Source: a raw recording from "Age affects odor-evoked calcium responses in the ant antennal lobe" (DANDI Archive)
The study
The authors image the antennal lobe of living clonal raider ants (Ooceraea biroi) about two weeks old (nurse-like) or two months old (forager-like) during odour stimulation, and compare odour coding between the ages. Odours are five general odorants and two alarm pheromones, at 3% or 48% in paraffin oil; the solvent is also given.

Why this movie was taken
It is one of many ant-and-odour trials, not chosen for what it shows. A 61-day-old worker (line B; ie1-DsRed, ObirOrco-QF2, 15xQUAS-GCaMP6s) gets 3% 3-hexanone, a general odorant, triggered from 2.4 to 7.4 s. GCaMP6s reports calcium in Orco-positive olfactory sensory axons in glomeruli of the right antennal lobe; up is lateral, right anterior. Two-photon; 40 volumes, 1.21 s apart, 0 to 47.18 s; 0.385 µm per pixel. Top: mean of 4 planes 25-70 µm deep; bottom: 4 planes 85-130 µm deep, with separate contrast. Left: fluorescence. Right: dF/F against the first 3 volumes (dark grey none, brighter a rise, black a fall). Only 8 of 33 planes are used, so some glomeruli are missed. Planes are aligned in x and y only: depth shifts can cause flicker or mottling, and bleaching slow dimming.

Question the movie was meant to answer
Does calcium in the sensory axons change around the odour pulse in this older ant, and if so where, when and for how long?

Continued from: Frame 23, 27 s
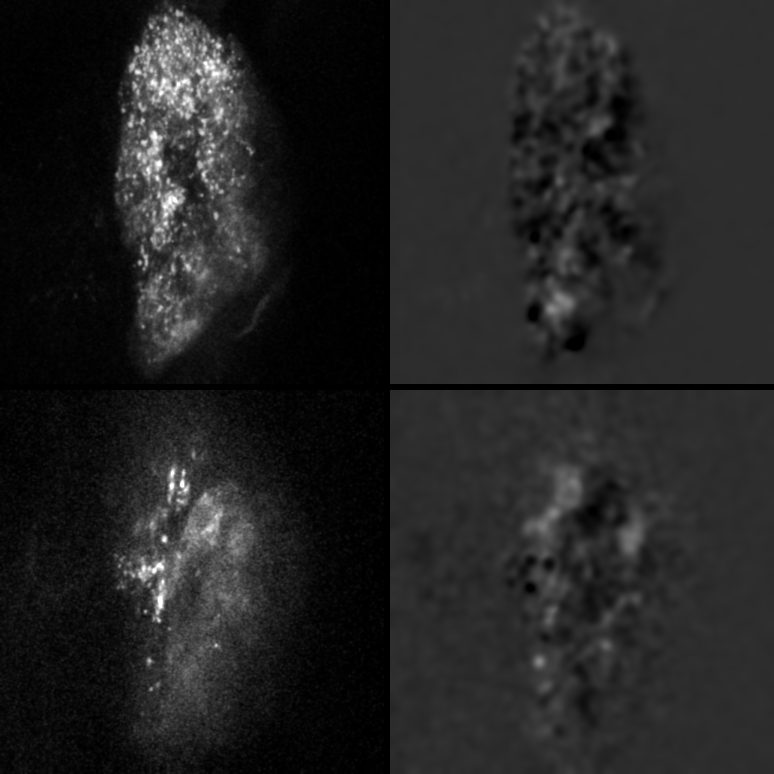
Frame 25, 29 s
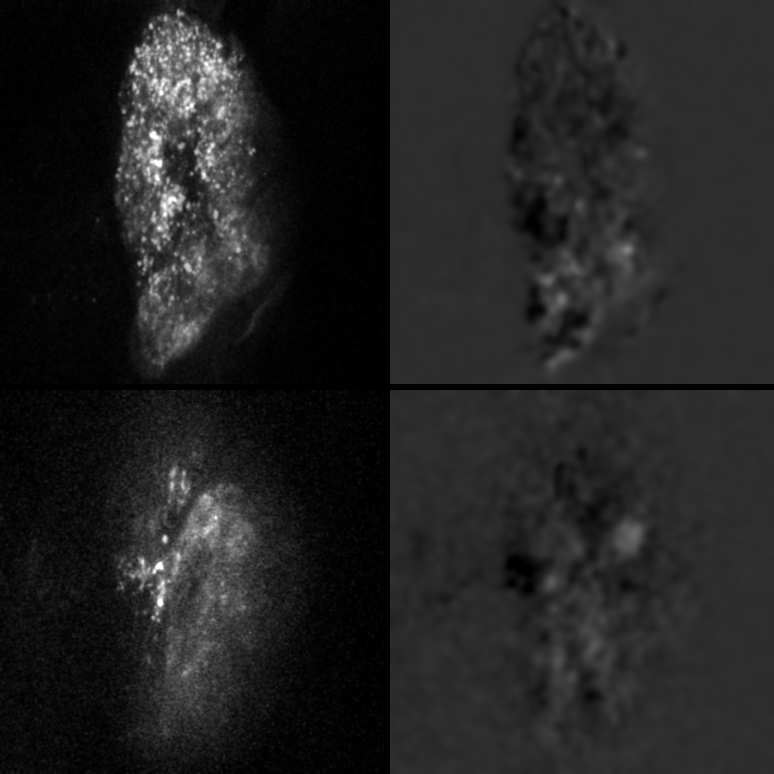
Sensory axons in the lateral-anterior glomerulus still hold a small calcium rise nearly 22 s after the trigger ended. It reads about 15% at 28 s and 17% at 29 s, against 19% at 27 s; these differences are too small to separate from movement, but they fit the continuing slow decline. The responding patch goes from a narrow, irregular shape to a compact, rounded one. That the signal lasts this long suggests residual odour drive or receptor firing, or very slow clearance.

The tissue has shifted again: the chain of rises along the deep lateral strands fades at 28 s and becomes faint dips at 29 s as the strands dim, while the posterior cluster's separate dips merge into a stronger one. Faint streaks of rise also return in the medial anterior mass, as at earlier depth changes. That the glomerulus keeps its signal while these reverse supports a real tail.

Shallow terminals lose their strong medial rise-and-dip pattern and gain edge rises medially and anteriorly, which again fits displacement better than recruitment.

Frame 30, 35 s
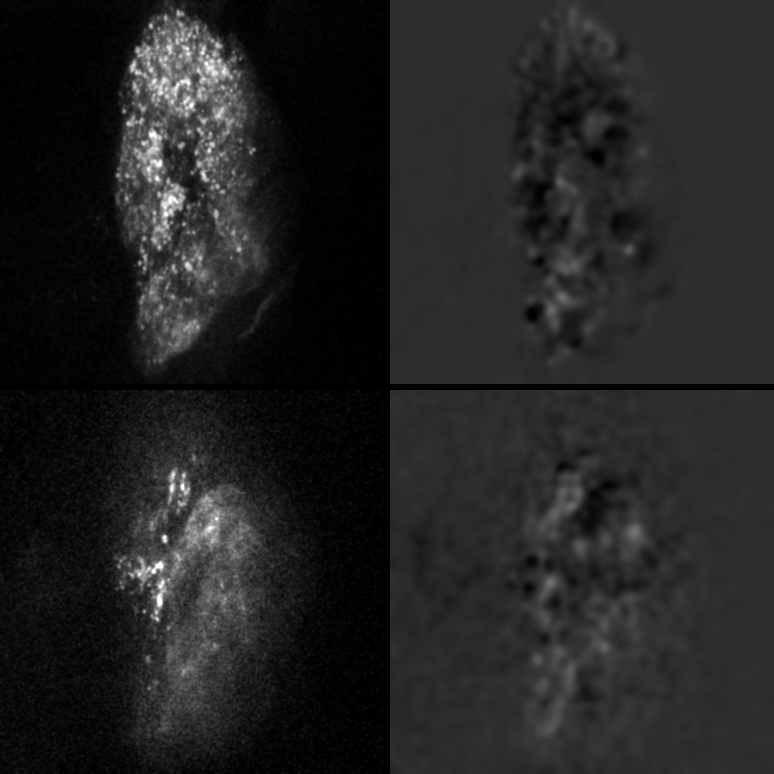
Sensory axons in the lateral-anterior glomerulus are nearing the end of a slow recovery. Their calcium signal reads 10-16% over these volumes, about a tenth of its highest level, and by nearly 28 s after the trigger ended it is little stronger than the surrounding mottling. With so little receptor drive left, transmitter release onto projection neurons should be near its resting level.

The tissue still alternates between two depths, but this allows matched comparisons. The deep lateral strands dip at both 30 and 33 s and rise at both 31 and 35 s, with the posterior cluster's dip strong in the first state and broken up in the second. Within these pairs the glomerulus falls from about 14% to 10% and from 16% to 14%, small steps in the direction expected of lingering clearance, though too small to be certain.

Shallow terminals show a small anterior rise ringed by dips at 31, 34 and 35 s, but it tracks this movement and is not convincing late recruitment.

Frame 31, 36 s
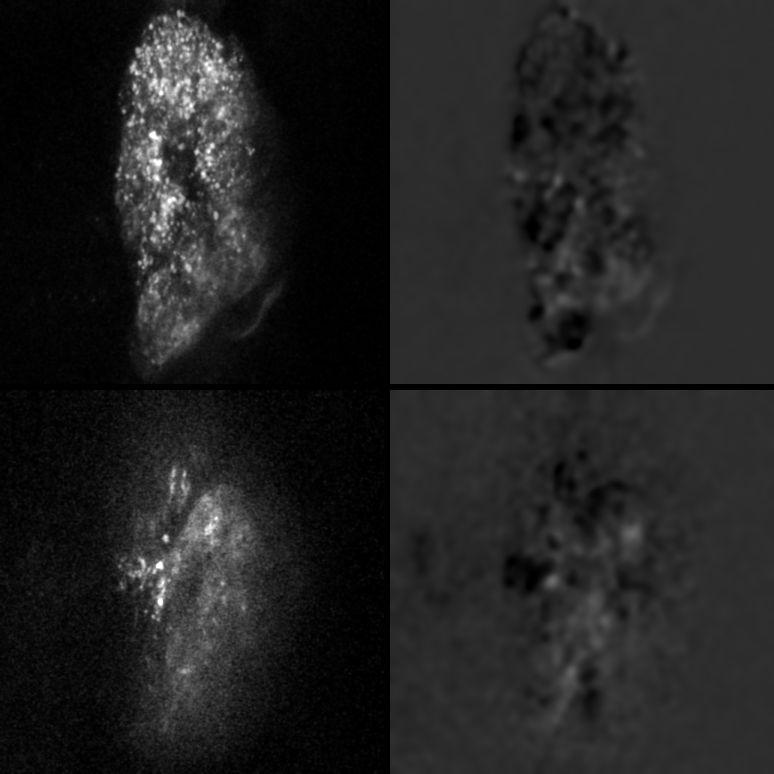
Sensory axons in the lateral-anterior glomerulus keep a small calcium rise about 29 s after the trigger ended, with no clear further recovery over this step. The compact patch is about as strong as at 35 s, while the tissue around it switches state again: the deep lateral strands dim and go from rise to dip, the posterior cluster's separate dips merge, and a diffuse medial rise returns. Because the small signal survives that switch, it probably includes some real residual calcium, from weak lingering drive or slow clearance, though a baseline mismatch from the shifted depth could contribute. Release onto projection neurons is presumably low.

Shallow terminals lose the small anterior rise seen at 35 s, which confirms it was not sustained recruitment. A strong dip forms near the medial tip as the fine strand outside the lobe changes shape and position, so displacement is likelier than inhibition of those axons.

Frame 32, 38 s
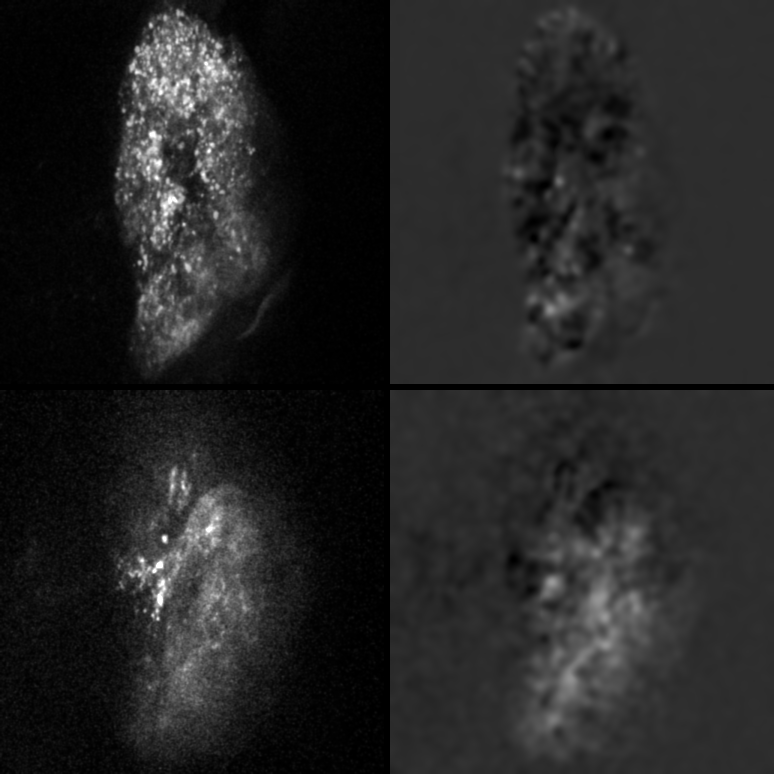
The deep sensory axons suddenly brighten across much of the anterior mass, but tissue movement explains this better than a late odour response about 30 s after the trigger ended. The rise runs far along the medial part, follows a strand and has no stable glomerular outline, while the raw fluorescence becomes brighter and hazier. At the same time the fine strand outside the shallow lobe straightens, and the dip near the medial tip gives way to a rise beside a smaller dip. Probably brighter neuropil has moved into or near the deep planes. Broad spontaneous firing or renewed odour drive is possible, but the shallow terminals show no matching general rise; only persistence at a steady depth would support it.

The lateral-anterior glomerulus keeps a small rise, but it now merges with these patches, so residual calcium in its terminals can no longer be separated from displacement. The lateral neighbour's crescent-shaped dip again fits a moved edge better than inhibition.

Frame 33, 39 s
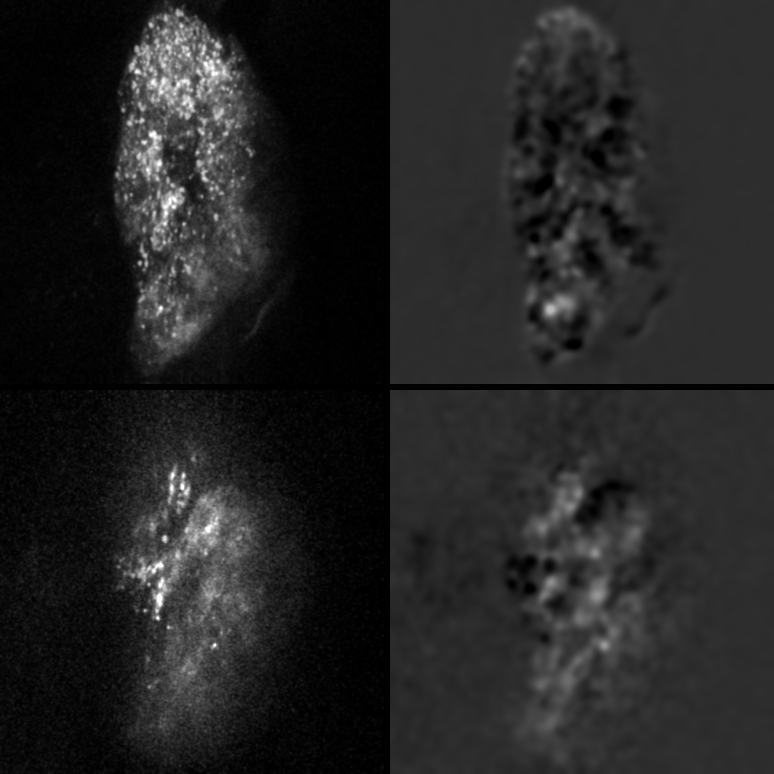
The broad brightening of the deep sensory axons about halves within one volume and breaks into pieces, about 32 s after the trigger ended, which weakens the case for a late odour response or spontaneous burst. What remains is a thin medial strand, a few puncta and faint patches, none filling a glomerulus. GCaMP6s decay could contribute to the fading, but the tissue changes depth at the same moment: the deep lateral strands sharpen and go from dip to rise, while the posterior cluster's dip splits into separate spots beside a small rise. This resembles the state at 31 and 35 s, so displaced axons explain the pattern best.

The lateral-anterior glomerulus no longer stands out from the surrounding mottling, so any residual calcium in its terminals is too small to separate from movement. The neighbour's crescent-shaped dip deepens along the same edge, again favouring displacement over inhibition. Shallow terminals gain deeper scattered dips and keep a small rise beside dips near the medial tip, while the strand outside the lobe dims; no glomerulus is convincingly recruited.

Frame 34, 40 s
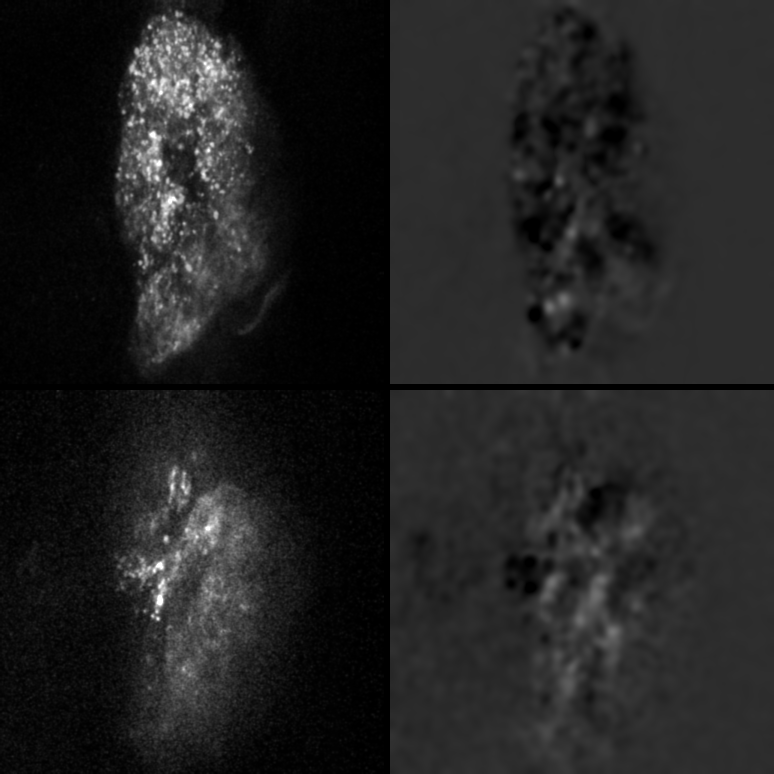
Sensory axons in the sampled glomeruli give no convincing new odour response about 33 s after the trigger ended. The lateral-anterior glomerulus has at most a faint rise beside its neighbour's dip, no stronger than the streaks elsewhere in the anterior mass. Calcium in its terminals has therefore probably returned close to baseline, leaving little extra drive onto projection neurons, although a small residue could be hidden by movement.

The deep lateral strands dim and their rise thins to weak streaks, while the posterior cluster keeps its separate dips. The tissue thus seems to lie between the two depth states seen earlier. The neighbour's crescent-shaped dip broadens inward, again as a displaced edge would. Medial rises still run as streaks without filling a glomerulus, and their continued weakening argues against a late recruitment.

Shallow terminals lose much of the rise near the medial tip and gain a sharp dip at its posterior edge as the strand outside the lobe brightens and shifts, which fits displacement better than inhibition.

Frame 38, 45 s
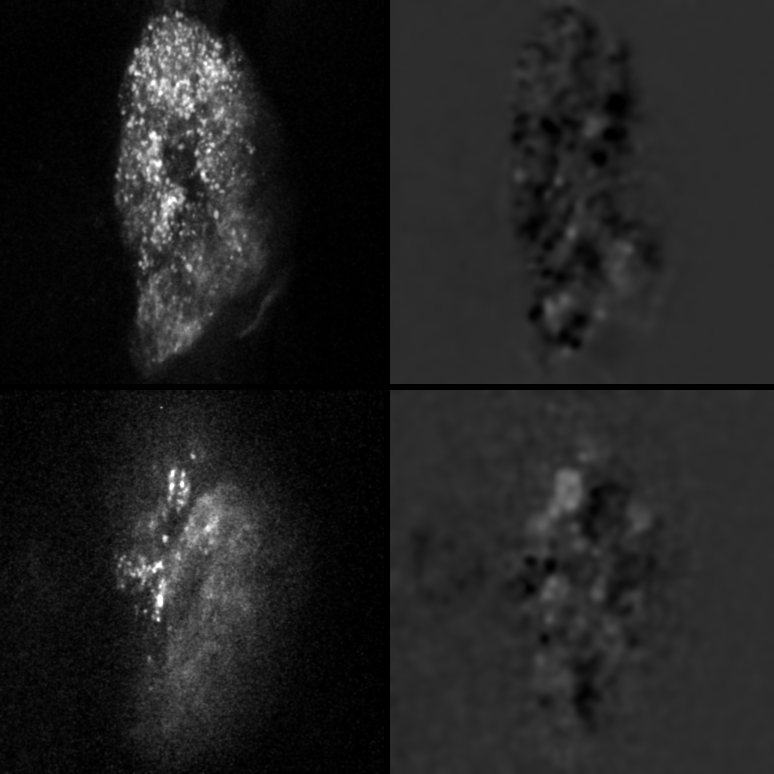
Sensory axons in the lateral-anterior glomerulus have now mostly recovered, about 37 s after the trigger ended. A faint rise persists anterior to the neighbour's crescent-shaped dip across changing tissue depths, so a little residual calcium is possible, but it is too weak to separate from baseline mismatch or a displaced edge. Any extra drive onto projection neurons is probably small.

The strongest rise now lies in the deep lateral strands, yet it probably does not mark new receptor input. It appears at 41 s, vanishes into weak dips at 42 s, partly returns at 44 s and strengthens by 45 s as the strands sharpen. GCaMP6s should not clear so completely within one volume, so axons moving through the sampled depth fit better. The medial streaks also fade and leave dips, further weakening the case for a late response or spontaneous burst.

Shallow terminals show a diffuse rise along the anterior-medial side from 41 s, but its changing outline and neighbouring dips resemble earlier displacement more than glomerular recruitment.

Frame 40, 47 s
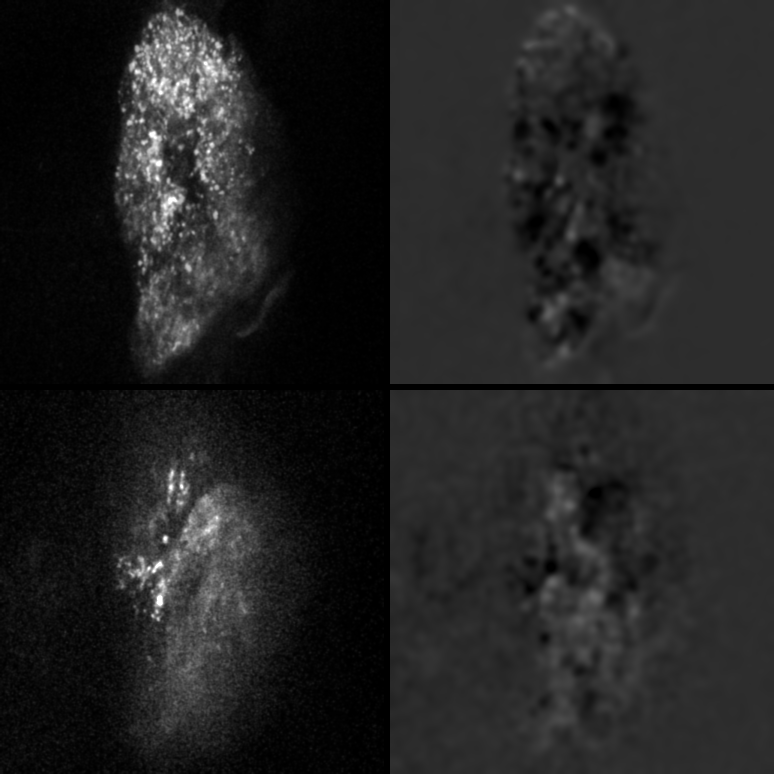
Sensory axons in the lateral-anterior glomerulus end the trial at or near baseline, almost 40 s after the trigger ended. The faint rise beside the neighbour's crescent-shaped dip thins to an arc at 46 s and is barely detectable at 47 s, so the residual calcium I allowed for at 45 s was probably mostly a displaced edge.

The deep lateral strands flip from strong rise to dip and back to a weaker rise, again too fast for GCaMP6s clearance alone. A diffuse rise spreads through the medial anterior mass, but it follows curved strands and fills no glomerulus, so movement is likelier than spontaneous firing. Shallow terminals show only an anterior-medial patch, a faint lateral rim and scattered dips.

In the sampled planes, then, one deep glomerulus responded strongly: its calcium rose from about 4-5 s, was highest at 8.5 s, had halved by about 16 s and reached background by about 40 s. A compact shallow patch probably gave a second, weaker response, rising from about 6 s and fading after 20 s. Without the solvent trial, specificity for 3-hexanone remains unproven, and one ant cannot show an age effect.

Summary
Olfactory sensory neurons carry odour signals from the antenna to the antennal lobe. In insects generally, axons sharing a receptor converge on one glomerulus, where calcium entry drives transmitter release onto projection neurons. GCaMP6s reports calcium in the Orco-positive axons here.

At rest (0-2.4 s) no glomerulus stood out. Axons in one compact glomerulus, deep in the lateral-anterior part of the lobe, began to gain calcium faintly at 4 s and strongly by 5 s (about 60%). They reached about 120% at 8.5 s, a second after the trigger ended. Their signal then declined more or less steadily: about 83% at 12 s, less than half its peak by 16 s, about a quarter by 23-24 s, about a tenth by 35 s and background by about 40 s. Apparent pauses and sudden drops, as at 10 and 21 s, coincided with tissue shifts.

A second, weaker response is probable. A compact patch in the medial third of the shallow lobe rose to about 30% by 7 s, stayed in place and faded after 20 s. Other rises and dips, including those over the lateral neighbour, changed along existing outlines, as expected when tissue moves in depth. The broad brightening at 38 s halved by 39 s and was probably movement too.

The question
Partly answered. Calcium rose after the odour trigger in sensory axons of one deep lateral-anterior glomerulus, as the 0, 5 and 12 s frames show clearly. It began about 1-2.5 s after the trigger, peaked near 8.5 s and decayed with a time constant of roughly 11 s, so that a quarter of it outlasted the pulse by some 16 s. A weaker shallow response (6-22 s) is probable. Weak responses elsewhere, or in the unsampled planes, cannot be excluded.

Another 3-hexanone trial of this ant shows a deep response in a matching place, with a similar size and slow decay, and a weaker shallow one. Its alarm-pheromone trial (4-methyl-3-heptanol) shows neither, which argues against an effect of airflow or the trigger alone. Without the solvent trial, however, specificity for 3-hexanone is unproven, and one ant says nothing about age.

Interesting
1. The response took about 7 s to halve and some 30 s to vanish. Two other older ants given 3-hexanone also decayed slowly, so this is not peculiar to the trial. Odour retained at the antenna, slow receptor shut-off or slow calcium clearance could cause it; in Drosophila too, some glomeruli show prolonged sensory-axon signals after odour offset (PMC5960692). The tail is certain, its cause is not. Measuring odour with a photoionisation detector, recording from the antenna and varying pulse length would separate these.

2. The responding glomerulus and its lateral neighbour sometimes appeared as bright rims around dim cores (10, 21 s). Sensory terminals may concentrate in the rim, as in honeybees (PMC4148592), leaving the core to other neurites. Confidence is moderate, because the pattern varied with depth. Full-depth stacks with synaptic and projection-neuron labels would test it.

3. The lateral neighbour darkened during the response, which could suggest presynaptic inhibition between glomeruli. However, its dip persists at 47 s, after the response has gone, and a similar dip develops in the same ant's alarm-pheromone trial, where the responding glomerulus stays silent. Displacement or bleaching is therefore likelier, and confidence in inhibition is low. Three-dimensional registration, solvent trials and GABA-receptor blockers would test it.

